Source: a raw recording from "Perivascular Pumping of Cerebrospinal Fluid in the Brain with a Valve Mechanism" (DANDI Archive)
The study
The authors image penetrating branches of the middle cerebral artery in living mice by two-photon microscopy, at two depths (0 and 100 µm), while puffing air on the whiskers to study functional hyperemia, the blood-flow response to neural activity. They ask how arterial wall motion could move cerebrospinal fluid along the spaces around these vessels.

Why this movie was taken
It is recording 2 from female C57BL/6JRj mouse 315, 92 days old, in the deeper plane (100 µm by session name; the file's stock description says 0 µm). FITC dye in the blood makes vessel lumens bright, so their width reports vessel diameter; cerebrospinal fluid is not labelled. One grayscale panel: the round profile near the centre is the penetrating artery in cross-section, with other vessels around it. Baseline 0 to 30 s, air puffs 30 to 60 s (protocol timing), no stimulus 60 to 89 s. Each of the 178 frames averages 57 raw frames (0.5 s), so heartbeat pulsation is not resolved. Contrast is fixed; motion and bleaching are uncorrected. Comb-like edges are a scan artefact. Scale not recorded; the picture may be rotated or mirrored.

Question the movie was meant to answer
Does the artery's diameter change around the whisker stimulation at this depth, and if so, when and how?

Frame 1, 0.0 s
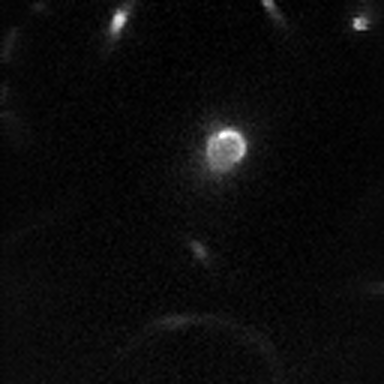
At rest before any whisker puff, the penetrating artery is carrying blood from the pial surface down into the cortex. FITC in the plasma fills its lumen, a nearly round cross-section about a tenth of the field wide. The lumen is dimmer in its core and has a bright crescent along part of its edge. Red cells exclude the dye, so this probably reflects a cell-poor plasma layer near the wall, although dye held at the endothelial surface or a slight tilt of the vessel could also contribute. The small bright profiles and the faint arc around it are neighbouring vessels, probably capillaries or small branches, cut crosswise or running partly out of the plane.

The unlabelled wall does the work: a ring of smooth muscle around the endothelium sets the diameter through its tone, and outside it lie the perivascular space and astrocyte endfeet. In other studies, active neurons and their partners release signals such as nitric oxide, prostaglandins and potassium that relax this muscle within a second or two, and the artery widens. Whisker puffs test that here. A widening wall would be expected to squeeze the surrounding fluid space, which is not visible. One frame gives a starting calibre; it cannot show whether the artery is steady or in slow vasomotion.

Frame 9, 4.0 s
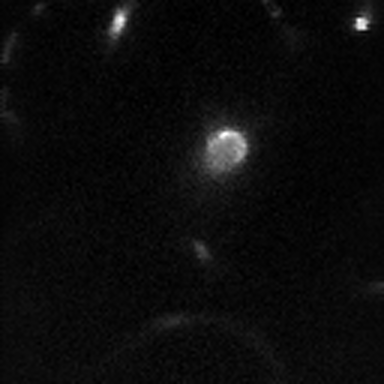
The artery holds its resting tone through these first 4 s of baseline. Its lumen stays about as wide as at the start, and the small differences in its edge are no larger than the flicker between neighbouring frames, so the smooth muscle shows no clear dilation or constriction. Slow vasomotion, typically cycling over about 10 s in other studies, cannot be excluded over so short a stretch.

The crescent along one side of the lumen persists while the core's texture varies. A lasting feature of the wall layer or vessel tilt would do this; a passing group of red cells would not.

One small neighbouring vessel dims, brightens again and then largely fades by 3.5 to 4 s. Dye-excluding red cells packed in a narrow lumen could do this. However, the faint arc also weakens as some edge vessels sharpen, so a slight shift of the tissue through the focal plane probably contributes, and this is not evidence of changed flow.

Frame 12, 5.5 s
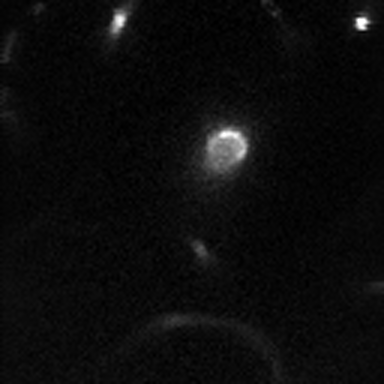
The artery is still holding its resting tone: its lumen keeps the same width and near-round outline from 4.0 to 5.5 s, so the smooth muscle ring shows no clear relaxation or constriction 24 s before the puffs.

The curved neighbouring vessel, which had weakened by 4 s, fills in again as a more continuous arc. Its return, without any change in the artery's calibre, fits the earlier suggestion that the tissue moves slightly through the focal plane, probably with breathing or small body movements; a changing share of red cells in this vessel could also contribute. The bright crescent along the artery's edge now looks a little more continuous, but it stays on the same side of the lumen. That again favours a lasting feature of the wall layer or vessel tilt, with passing red cells or the small focal shift altering its strength. Neither change is evidence of altered flow.

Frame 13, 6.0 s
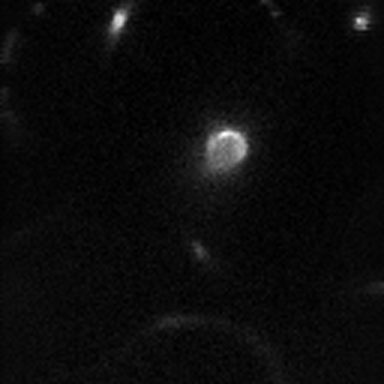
The artery keeps its resting tone over this half second: its lumen has the same width and near-round outline at 6.0 s as at 5.5 s, so the smooth muscle shows no measurable relaxation or constriction.

What varies is the dye signal, not the calibre. The crescent along the artery's edge stays on the same side but loses strength along its flank, while one compact neighbouring vessel dims clearly, the arc becomes faint and patchy again, and another bright neighbour barely changes. Each frame averages half a second, and in other studies tens of red cells cross a cortical capillary per second, so single passing cells should largely average out. Slight tissue motion through the focal plane is therefore the likelier cause, affecting each vessel according to its angle and depth; a brief rise in red-cell content in the dimmed vessel remains possible. Like the earlier flicker, this is baseline variability, not a vascular response.

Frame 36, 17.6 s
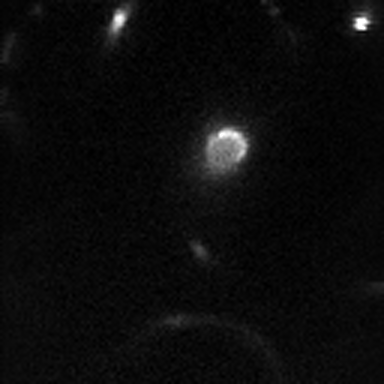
The artery holds its resting tone through this baseline stretch. From 6.0 to 17.6 s its lumen keeps the same width and near-round outline, with no progressive widening or narrowing. The record now spans more than one typical 10 s vasomotion cycle, so a large slow oscillation of the smooth muscle looks unlikely here. Small ones, close to the blur of the lumen edge, could still be missed.

The bright crescent strengthens somewhat but stays on the same side, again fitting a lasting feature of the wall layer or vessel tilt.

The compact neighbour that was dim at 6.0 s is bright at 8.0 s, dim again at 10.1 s, then bright through 17.6 s, while the other bright neighbour and the arc change little. This vessel-specific flicker makes tissue motion a less secure explanation than the 6.0 s note suggested; uneven red-cell content, or a vessel especially sensitive to focus, is also plausible.

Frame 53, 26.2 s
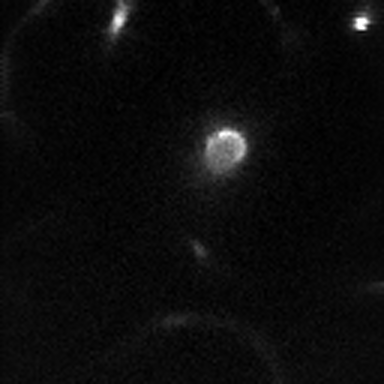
The artery holds its resting tone to 26.2 s, about 4 s before the puffs are due. Its lumen keeps the same width and near-round outline, with no sustained widening or narrowing, so the smooth muscle enters stimulation from a steady calibre, within the blur of the lumen edge. The crescent stays on the same side, still fitting a lasting feature of the wall layer or vessel tilt.

The surrounding microvessels do change at 26.2 s: a neighbour seen only as short segments until 24.6 s now shows as a longer, curved vessel, the elongated bright neighbour beside it extends further, and the arc on the opposite side of the artery is fainter. Opposite changes in separate vessels are best explained by the tissue shifting or tilting slightly through the focal plane, probably because the animal moved; plasma refilling a capillary is possible but explains less. An artery crossing the plane steeply would be little affected, consistent with its unchanged profile.

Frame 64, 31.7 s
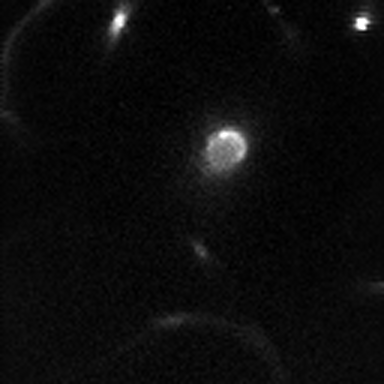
The artery has not visibly dilated about 1.7 s into the scheduled puffs. Its lumen keeps the same width and near-round outline from 26.2 s through puff onset at 30 s to 31.7 s, and its edge varies no more than it did during baseline. In other studies in rodents, functional hyperemia begins within about 1 to 2 s of stimulation [PMC11369082], so this is still early. A small first dilation could be hidden in the blurred lumen edge, and the muscle may respond later, weakly or not at all at this site.

The long curved microvessel near the edge of the field weakens by 27 to 28 s, then fills in more brightly by 30.7 to 31.7 s, while a faint vessel on the other side also becomes clearer. Because several vessels change while the artery does not, a small focal shift, perhaps as the animal reacts to the puff, is the likelier cause. More plasma in these capillaries is possible, but similar changes occurred before stimulation, so they do not show hyperemia.

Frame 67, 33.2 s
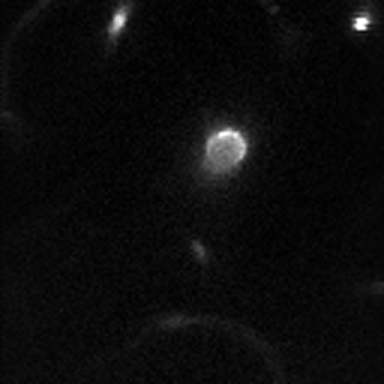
The artery may be starting to dilate about 3.2 s into the scheduled puffs. Between 31.7 and 33.2 s its lumen widens by about 3%, from slightly under its baseline mean to about 2% over it. That is only the top of the range seen at rest, so this alone cannot be told from baseline flicker. The timing is right for the smooth muscle's first relaxation: functional hyperemia in rodents begins within about 1 to 2 s of stimulation [PMC11369082], and puff delivery is known here only from the protocol.

The long curved microvessel that had filled in by 31.7 s fades over the next 1.5 s, along with the faint vessel on the other side of the artery, while the arc changes little. This reversal while puffing should be continuing weakens the idea of sustained extra capillary plasma and fits the tissue drifting back through the focal plane, although changing red-cell content could contribute.

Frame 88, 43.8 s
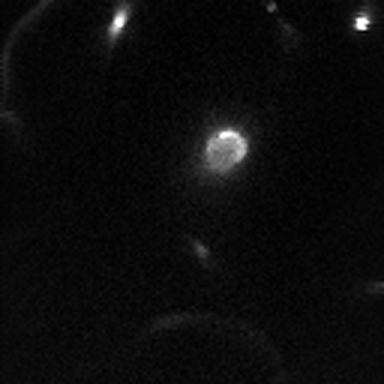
The artery dilates briefly, then regains its resting tone while the scheduled puffs continue. From 33.2 s its lumen widens to about 4% above baseline at 35 to 36 s. The wall moves outward most on the crescent side and the flank beside it. The lumen starts narrowing by about 37.5 s and is back at baseline width by about 40 s, staying there at 43.8 s. The change is small but lasts several frames, exceeds any multi-second swing of the baseline, and comes 2 to 5 s after scheduled puff onset, so the smooth muscle most likely relaxed in response. The artery's other small sideways shifts bring no such widening, which makes tissue motion a poorer explanation.

In awake mice whose whiskers are stimulated for 30 s, penetrating arterioles dilate within the first 5 s and then widen further [PMC9780254]. Here the early phase appears and then subsides. In other mice of this study the artery peaks at the same time, but 8 to 26% above baseline, so this artery's response is weak. A site at the margin of the activated whisker area, the animal's state or weak puffs could explain that. A 4% widening should displace only a little surrounding fluid.

The long curved microvessel brightens at about 38 s, fades by 42.8 s and is bright again at 43.8 s, when the arc is at its faintest. Slight tissue tilt could do this, though local changes in red-cell content remain possible.

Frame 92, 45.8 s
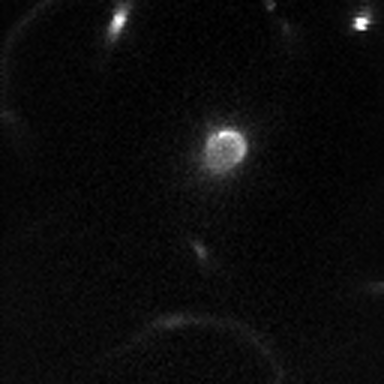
The artery holds its resting calibre almost 16 s into the scheduled puffs. From 43.8 to 45.8 s its lumen stays within baseline flicker, and the dim, blurred side varies only as it did at rest. The smooth muscle, having relaxed briefly around 35 s, has regained its tone and shows no second relaxation here, although a change of 1 to 2% could still be missed.

The microvessels on opposite sides of the artery trade brightness, with some flicker on the way. The arc fills in along more of its length by 45.8 s while the long curved vessel fades, reversing the pattern seen at 43.8 s. A general rise in capillary plasma should not brighten one and dim the other, so this again favours slight tissue tilt or focal drift, probably from small body movements. Blood being redistributed between capillaries could look similar, but the frames give no direct sign of it.

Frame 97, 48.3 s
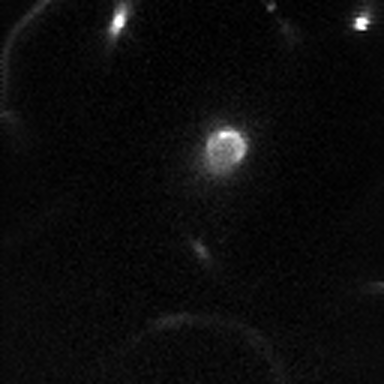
The artery stays at its resting calibre about 18 s into the scheduled puffs. From 45.8 to 48.3 s the lumen keeps the same width; its dim side, opposite the crescent, becomes softer and then sharper from one half second to the next without moving steadily outward. The smooth muscle therefore shows no second relaxation after the brief one near 35 s, though a change of 1 to 2% could be lost in that blurred edge.

The long curved microvessel is faint until about 46.8 s, then fills in over the next 1.5 s to become a continuous line, while the arc across the artery is fainter than at 45.8 s. This resembles the opposite pairing seen at 43.8 s, now returning after the reversal at 45.8 s. Repeated back-and-forth while the artery holds its width again favours slight tissue tilt or focal drift, probably from body movement. More plasma in that one capillary remains possible, but it would not by itself explain the weakening arc.

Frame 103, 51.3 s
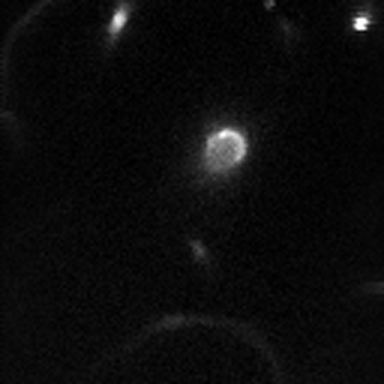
The artery keeps its resting tone about 21 s into the scheduled puffs. From 48.3 to 51.3 s its lumen holds its width across its sharp edges, and the soft side opposite the crescent varies from one half second to the next; the last half second is about 1% wide, within resting flicker. The smooth muscle therefore shows neither a second relaxation nor a constriction beyond 1 to 2%. In awake mice, arterioles stimulated this long usually keep widening [PMC9780254], so the later phase of the response is absent or very weak so far.

The long curved microvessel loses much of its signal by 48.8 to 49.3 s and stays mostly weak, while the arc across the artery can be followed somewhat further along its fainter limb. This reverses the 48.3 s pattern once more, again favouring slight tissue tilt or focal drift over a shared rise in capillary plasma, though changing red-cell content in either vessel could contribute.

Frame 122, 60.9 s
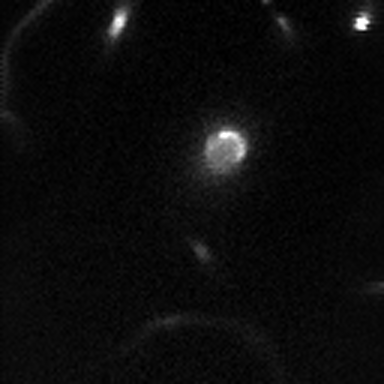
The artery reaches the scheduled end of the puffs (60 s) at its resting calibre. From 51.3 to 60.9 s its lumen keeps its mean width, and its soft side varies without a lasting outward or inward shift. Over the 30 s stimulus window the smooth muscle at this depth has therefore relaxed once, briefly and by about 4% near 35 s, with no sustained or later relaxation beyond 1 to 2%. In awake mice the later phase of a 30 s response is lost when NMDA receptors are blocked, the arteriole then returning quickly to baseline after its first peak [PMC9780254]. That shows the two phases can separate, but these frames cannot say why only the first appears here. Adaptation, animal state or a weakly driven site are all possible.

The long curved microvessel stays mostly faint until about 57 s, then strengthens unevenly to 60.9 s, when the arc is weaker. Two short vessel segments also slide slightly along their own length while the artery stays put, as obliquely running vessels would if the focal depth changed. This strengthens the case for small tissue motion, though changing red-cell content may contribute.

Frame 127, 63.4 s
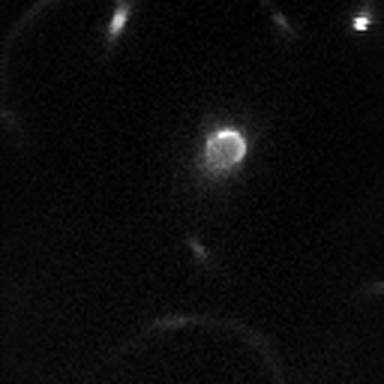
The artery passes the scheduled end of the puffs without a visible change in tone. From 60.9 to 63.4 s its lumen keeps the same width across its sharp edges. The soft side opposite the crescent looks fuller at 62.4 s and dimmer at 63.4 s, within its usual flicker. In other studies, a dilated artery narrows back over several seconds once stimulation stops, sometimes undershooting its resting width. Neither is visible here, as expected if the smooth muscle had already regained its tone by about 40 s, although 3 s is short and a change of 1 to 2% could still be hidden.

The long curved microvessel fades unevenly over this interval while the arc's fainter limb becomes a little easier to follow, and two short vessel segments shift slightly along their own length. Obliquely running vessels would do this if the focal depth drifted, so small tissue motion remains the likelier cause. Falling capillary plasma after the stimulus could dim one vessel, but would not by itself explain the shifts.

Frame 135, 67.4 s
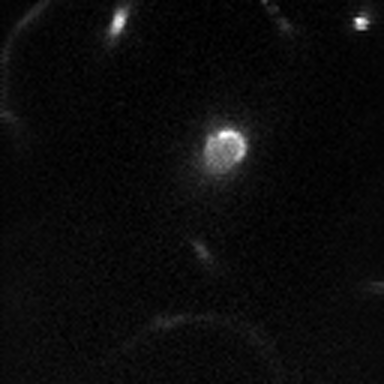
The artery keeps its resting tone 7 s after the scheduled end of the puffs. From 63.4 to 67.4 s its lumen holds the same width across its sharp edges. The soft side looks slightly better defined at 67.4 s, but it varies this much between neighbouring half seconds. The smooth muscle shows no undershoot beyond 1 to 2%.

Two neighbouring microvessels switch together instead. Between 64.4 and 65.4 s the compact vessel that had been steadily bright loses almost half its dye signal and stays dim. In the same second a short vessel near it, faint through the puffs, flashes bright at 64.9 s, fades by 65.4 s, returns at 65.9 s, then looks faint and broken. A change in how red cells and plasma divide between nearby branches would dim one and brighten the other. A small focal shift could too, and the artery does move slightly sideways around 64 to 66 s; but it moves back while the compact vessel stays dim, which makes focus alone less convincing. The short vessel's fast, local flicker could be plasma gaps alternating with clusters of dye-excluding red cells.

The long curved microvessel also fills in again from about 64.4 s, with little consistent change in the arc.

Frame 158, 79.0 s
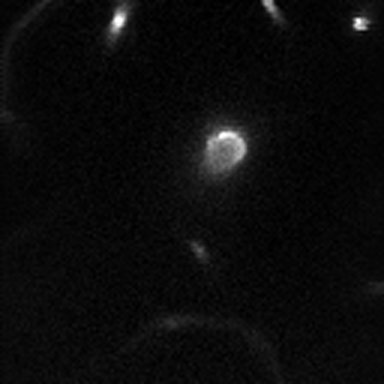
The artery stays close to its resting tone to 79.0 s, 19 s after the scheduled end of the puffs. From about 72 s its lumen averages roughly 2% narrower than baseline, similar to its width in the first seconds of the recording. A slight rise in smooth muscle tone could do this, but so could dye bleaching or slow focal drift, so it is not a clear undershoot.

The compact neighbour that dimmed at 65 s stays dimmer than during the puffs throughout. The short vessel that was faint and broken at 67.4 s is bright by 69.4 s, beaded at 71.4 s and mostly continuous afterward. A lasting change in both fits a shift in how red cells and plasma are shared between them. The beading fits uneven packing of red cells and plasma, but the short vessel's visible length also changes, so focal motion probably contributes.

The long curved microvessel fades around 72 s, recovers by 75.0 s and weakens again. The arc does not reliably do the opposite, so a simple tilt between the two is only weakly supported here.

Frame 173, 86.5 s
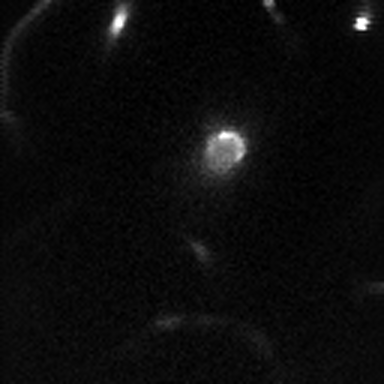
The artery is slightly narrow at 86.5 s, almost 27 s after the scheduled end of the puffs. From 79.0 s its lumen averages about 2% below baseline, dipping by 2 to 4% near 84 s and again at 86 to 86.5 s. The smooth muscle may be holding a little more tone than at rest, as in slow vasomotion, but dye bleaching or focal drift could give changes of this size, and nothing ties them to the puffs. The small early dilation remains the only clear widening in this trial. Heartbeat pulsation is averaged out.

The compact neighbour, dim since 65 s, regains its full brightness at 83 s. The short vessel that was mostly continuous at 79.0 s weakens and breaks into beads by 82.5 s, staying uneven afterward. The near-simultaneous change undoes part of the 65 s switch, which fits red cells and plasma being divided differently between these vessels, a change in focus, or both. The long curved microvessel fluctuates and ends stronger while the arc becomes patchier.

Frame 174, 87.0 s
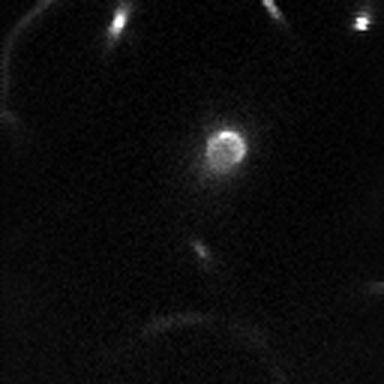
The artery keeps its slightly narrow calibre over this half second, 27 s after the scheduled end of the puffs. Its lumen has the same width across the sharp edges at 87.0 s as at 86.5 s. The soft side opposite the crescent is a little dimmer and less rounded, within its usual flicker, so the smooth muscle shows no change in tone.

The microvessels change without it. The arc loses its bright patch and becomes more even and easier to follow at both ends, while the long curved vessel weakens slightly, a pairing that slight tissue tilt or focal drift could produce. A short vessel near the edge of the field brightens and can be followed further along its length, and the small segment between artery and arc becomes more compact. Focal motion could produce both, though shifting red-cell and plasma content may contribute, particularly to the arc's lost patch.

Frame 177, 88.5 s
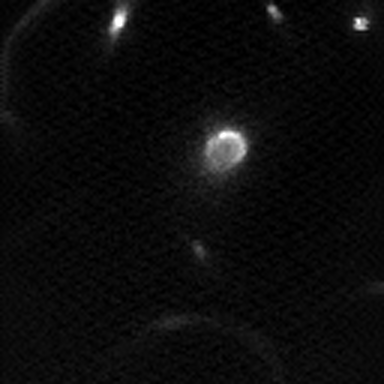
The artery widens back toward its baseline calibre, about 28.5 s after the scheduled end of the puffs. From 87.0 to 88.5 s its lumen regains about 3%, which cancels the slight narrowing of the previous seconds without exceeding the resting width. A small relaxation of the smooth muscle could do this, but so could a focal shift, because several microvessels change in the same 1.5 s. It is not a late dilation.

The compact neighbour loses about a third of its signal at 87.5 s, just as the short vessel near it stays bright and elongated. The short vessel then abruptly shortens and dims at 88.0 s before partly brightening again. The arc's limbs are easiest to follow at 87.5 to 88.0 s and then fade, and the long curved vessel is brightest at 87.5 s and fades too, so the opposite pairing is absent here. A small focal shift could explain these abrupt changes, as could red cells and plasma being redistributed between the neighbouring vessels.

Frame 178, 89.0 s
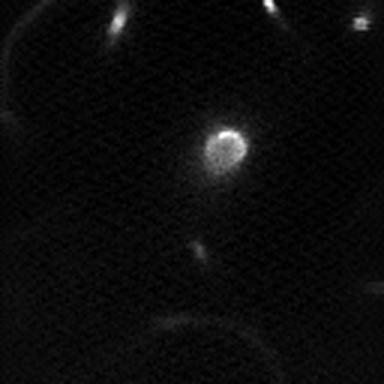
The artery is at its resting calibre in this last half second, about 29 s after the scheduled end of the puffs. Its lumen has almost the same width across the sharp edges at 89.0 s as at 88.5 s, and the soft side opposite the crescent reaches slightly further but stays diffuse, within its usual flicker. The smooth muscle therefore shows no late dilation above baseline. The speckle inside the lumen is finer, but it is probably detection noise, since single red cells in fast arterial flow would blur out over half a second.

The short vessel that shortened at 88.0 s brightens and slides along its own length, while the elongated and compact bright neighbours dim and the arc's brighter stretch weakens slightly. An oblique vessel would slide like this if the focal depth shifted, which favours small tissue motion over red-cell clustering here, though red-cell content may contribute to the dimming.

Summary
A penetrating artery carries blood down into the cortex, and smooth muscle around its endothelium sets its diameter. In other studies, signals from active neurons relax this muscle within seconds, and simulations suggest that such dilation exchanges fluid in the surrounding perivascular space [PMC7441569]. Here the muscle held a steady tone through baseline (0 to 30 s), with flicker of about 1%. It then relaxed briefly: the FITC-filled lumen widened by about 4%, peaking at 35 to 36 s, and was back at baseline width by about 40 s, with the scheduled puffs still running. No later dilation followed. The lumen averaged about 2% narrower from about 72 s, which bleaching or focal drift could also produce, and returned to baseline width at the end. Any stimulus-driven fluid displacement was probably small and brief; neither fluid nor neural activity was measured.

The microvessels varied more. A long curved vessel, only short segments at first, appeared at about 26 s and then faded and refilled repeatedly. An arc across the artery sometimes did the opposite, but the pairing is loose. This began before the puffs and continued after them, so slight tissue motion or changing red-cell content is likelier than hyperemia. Two other neighbours switched together at about 65 s, 5 s after the puffs.

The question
Yes, but only slightly and transiently. The artery begins to widen between about 32 and 34 s, 2 to 4 s after scheduled puff onset, peaks about 4% above baseline at 35 to 36 s, and is back by about 40 s. The change appears at several brightness levels of the lumen edge and in both directions across it, and it exceeds every multi-second swing of the baseline. Arteries of two other mice in this study peak at the same time, 8 to 26% above baseline, which supports a real but weak response. In two other recordings of this mouse the early rise is only about 2 to 3%, close to their resting fluctuation. A sustained or later dilation of more than 1 to 2% is not seen, although awake mice usually widen further during 30 s of stimulation [PMC9780254]. Puff delivery is known only from the protocol. One trial cannot separate a weakly responsive artery from weak puffs, an unfavourable animal state or a site at the margin of the activated area, and a contribution from focal motion is not fully excluded.

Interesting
1. The artery keeps a bright crescent on the same side of its lumen throughout. It could mark a cell-poor plasma layer, dye at the endothelial surface, or vessel tilt. It moves outward with the wall during the 35 s dilation. Persistence is certain, cause is not. A z-stack would test tilt; fast line scans with labelled red cells, plus a glycocalyx label, would separate the others.

2. A compact vessel near the edge of the field loses almost half its signal at about 65 s and regains it at 83 s, while a short vessel beside it brightens at 65 s and breaks into beads by 82.5 s. Early in the recording the short vessel was also bright while the compact one was dim. Red cells and plasma dividing differently between nearby branches could do this. Confidence is low, because the short vessel's visible length also changes, as focal motion would cause. Line scans along both, with motion tracking, would decide.

3. The artery has no visible capillaries within about one and a half of its diameters of its wall. In other studies, cortical arteries have such a capillary-free zone, attributed to the oxygen they release. Moderate confidence: this is one plane, and dim vessels could be missed. A z-stack would map the zone, and an oxygen probe would test the cause.

